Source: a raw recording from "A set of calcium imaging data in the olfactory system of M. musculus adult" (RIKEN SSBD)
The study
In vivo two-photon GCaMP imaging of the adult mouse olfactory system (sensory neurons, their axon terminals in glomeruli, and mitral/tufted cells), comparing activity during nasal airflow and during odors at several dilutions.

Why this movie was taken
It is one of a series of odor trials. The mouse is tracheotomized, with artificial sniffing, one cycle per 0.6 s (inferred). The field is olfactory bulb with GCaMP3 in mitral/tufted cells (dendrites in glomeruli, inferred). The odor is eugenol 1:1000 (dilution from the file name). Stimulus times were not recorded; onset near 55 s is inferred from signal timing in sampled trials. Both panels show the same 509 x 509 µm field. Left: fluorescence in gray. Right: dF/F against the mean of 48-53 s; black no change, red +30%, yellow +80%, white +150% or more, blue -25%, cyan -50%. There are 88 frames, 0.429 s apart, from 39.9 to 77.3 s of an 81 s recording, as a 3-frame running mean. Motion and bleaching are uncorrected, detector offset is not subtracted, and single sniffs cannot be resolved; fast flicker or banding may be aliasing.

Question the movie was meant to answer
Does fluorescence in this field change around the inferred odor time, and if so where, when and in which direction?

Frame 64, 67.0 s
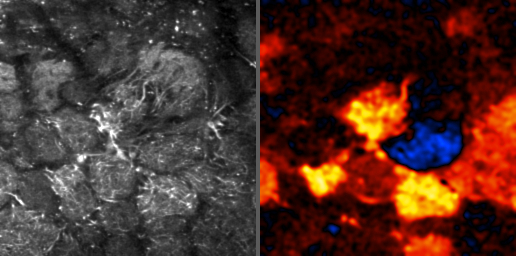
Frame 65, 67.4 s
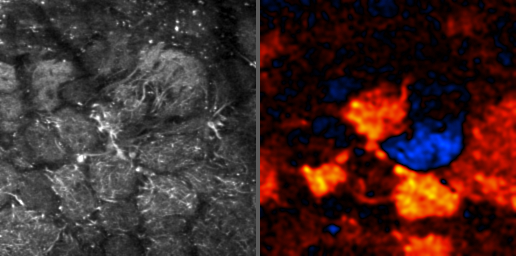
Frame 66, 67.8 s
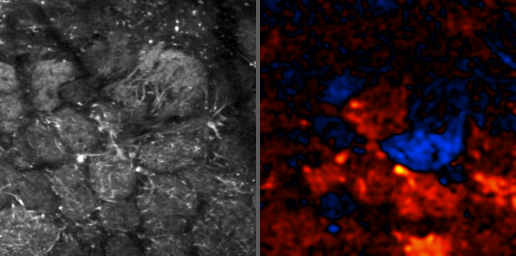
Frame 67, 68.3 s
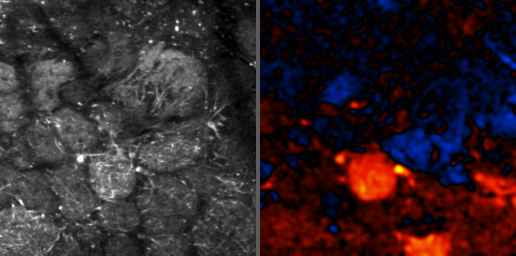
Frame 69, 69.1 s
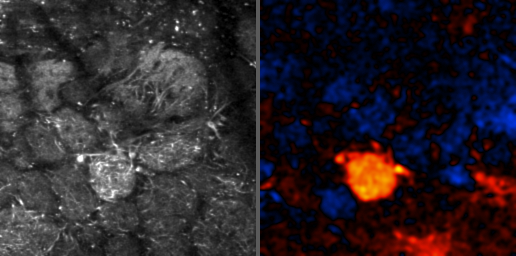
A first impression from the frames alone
A cell beside the round glomerulus stays active into the mesh-like glomerulus's post-odor state. Seen: this soma gains calcium at 67.4-67.8 s as the round glomerulus collapses, before the mesh-like tufts rise. Its process, directed toward the round glomerulus, is visible until about 69 s and fades by 70.9 s, while the soma stays as high as the mesh-like tufts to the end. Inference: the cell may have access to both channels, for example a tufted or juxtaglomerular cell bordering two glomeruli, and its early rise could contribute to the late state. Two overlapping cells are a real alternative.

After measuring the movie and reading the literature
Border cell stays active during and after odor
In 3 of 3 eugenol trials of one field, a small cell at the edge of a mouse olfactory-bulb glomerulus switched on slowly during the odor and stayed on after it ended; nothing visible shows that it links two glomeruli, and it more likely belongs to the neighbour that is also active afterward.

Tests that would decide this, tracing the cell in depth and silencing it, cannot be run on these movies; anatomy and cause are therefore inferred or untested throughout.

A small bright cell body sits between three glomeruli: one driven by eugenol ('round'), one suppressed during it ('elongated'), and one that fires at onset, adapts, then becomes strongly active after the odor ('mesh-like'). The first reader proposed that this cell reaches both round and mesh-like channels and that its early rise helps start the late state.

The sustained activity is real and repeats in 3 of 3 eugenol trials of this field, for this one cell. It rises about a second after the glomeruli, holds through the odor and stays as high afterward (main: base 85, odor peak 206, post-odor 185). Drift, background and averaging cannot produce that. But the cell does not switch on at offset. The offset step is under 20% on an existing plateau, clear in 2 of 3 movies, and its lead over the tuft is about one frame of a three-frame average. No causal order can be claimed.

The process toward the round glomerulus does not support a bridge. Its bead copies the round glomerulus (R2 0.976); the blurred spot between fades over seconds while the soma stays high, although only in main does it reach baseline. In Eugenol_4 a stalk is visible on the opposite side, toward the mesh-like edge. In all three movies that stretch has the soma's balance of odor and post-odor gain, not that of the adjacent dendrite, and exceeds blur controls. It could still be a crossing.

Of 19 bright spots active in both epochs, 17 lie in or around the mesh-like glomerulus and none in the round one. Of three visible border somata, two have the profile, one of them away from the round glomerulus. I infer a mesh-like-associated cell with slow, sustained calcium (about 55%).

Several results go against that. Almost no tuft pixel has the soma's odor-period share; mesh-like input alone explains only 77% of its signal, and an added odor-driven trace raises this to 91-92%. Two nearby spots active in both epochs lie on a mainly odor-driven dendrite, and two are far away. Two stacked cells (about 25%) remain possible, with a 1 um centroid shift. Access to the round glomerulus is about 10%: an unrelated odor-driven glomerulus fits equally well.

The source paper could not be found. The nearest opened paper, PMC3578271, already shows border cells with onset and offset responses clustered at a parent glomerulus. What remains new is one cell sustained in both epochs beside a tuft that adapts: a modest further example.

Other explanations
1. Two overlapping cells, one odor-driven and one post-odor, about 25%. For: late-odor vs post spatial r is 0.82-0.93, below split-half r of 0.97-1.0; the centroid shifts in the same y direction in 3 of 3 movies; a diffuse band leads right from the soma only in odor; NMF separates an odor part shared with that band. Against: the shift is only 1 um, and NMF can split one cell the same way. Needs a z-stack.

2. One cell with true access to both round and mesh-like glomeruli (periglomerular, short-axon or external tufted), about 10%. For: mesh plus round fits with R2 0.911; an odor-period band runs right from the soma. Against: mesh plus an unrelated odor-driven glomerulus ('upper') fits as well (0.920); the bead copies round and is gone while the soma stays high; the spot between loses about 75-100% of its odor gain while the soma loses none of its late-odor level; the other border cell does not touch round.

3. One cell with input from mesh-like plus some other odor-driven source (for example the upper glomerulus dendrite nearby), about 7%. For: fit 0.920. Against: no visible connection.

4. Scattered light, drift, clipping or averaging, under 5%. Background at (138,178) goes 28, about 50, 31 while the soma goes 85, 206, 185; drift is small; the unclipped movies show the same. Averaging cannot create the plateau, but can create or blur a one-frame lead.

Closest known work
Nearest: PMC3578271 (passages opened). In vivo, mouse juxtaglomerular neurons show ON, OFF and inhibited responses, and about 80% of responding cells lie within 20 um of the border of a glomerulus with the same odor specificity. Same: a border cell that may share the post-odor state of its neighbour. Differs: synthetic dyes, about 2 s pulses, transient OFF responses. Left as new: only that one border cell is sustained in both epochs while its probable parent tuft adapts during the odor.

PMC5890244 (passages opened): sister mitral/tufted cells of one glomerulus respond with diverse timing, excitatory and inhibitory; spikes, not this post-odor state.

PMC5247448 (passages opened): periglomerular cells usually enter one or at most two glomeruli, and dopaminergic cells are multiglomerular; anatomy behind the dual-access rival.

PMC8059884 (passages opened): glomerular glutamate signals include prolonged increases that return slowly after odor offset; tuft level.

PMC3610170 (passages opened): sniff bursts can give apparent offset responses; unlikely if sniffing is artificial, which is itself inferred.

PMC6397952 (passages opened): mitral/tufted cells signalling concentration increments or decrements per sniff; other time scale.

PMC13116878 (abstract opening only): airflow helps drive glomerular basal activity.

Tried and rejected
Fitting soma from mesh plus round: it fits, but mesh plus an unrelated odor glomerulus fits as well. Mesh-only with two time constants: 77%, odd weights, so simple slow calcium is not enough. NMF: cannot tell one cell from two. A lead of soma over tuft: one smoothed frame at most, missing in Eugenol_5. An earlier claim of mine that activity in both epochs is confined to the mesh-like glomerulus: narrowed to 17 of 19 spots. Left/right soma halves in main: the left half clips, not used. First script failed on a missing module.

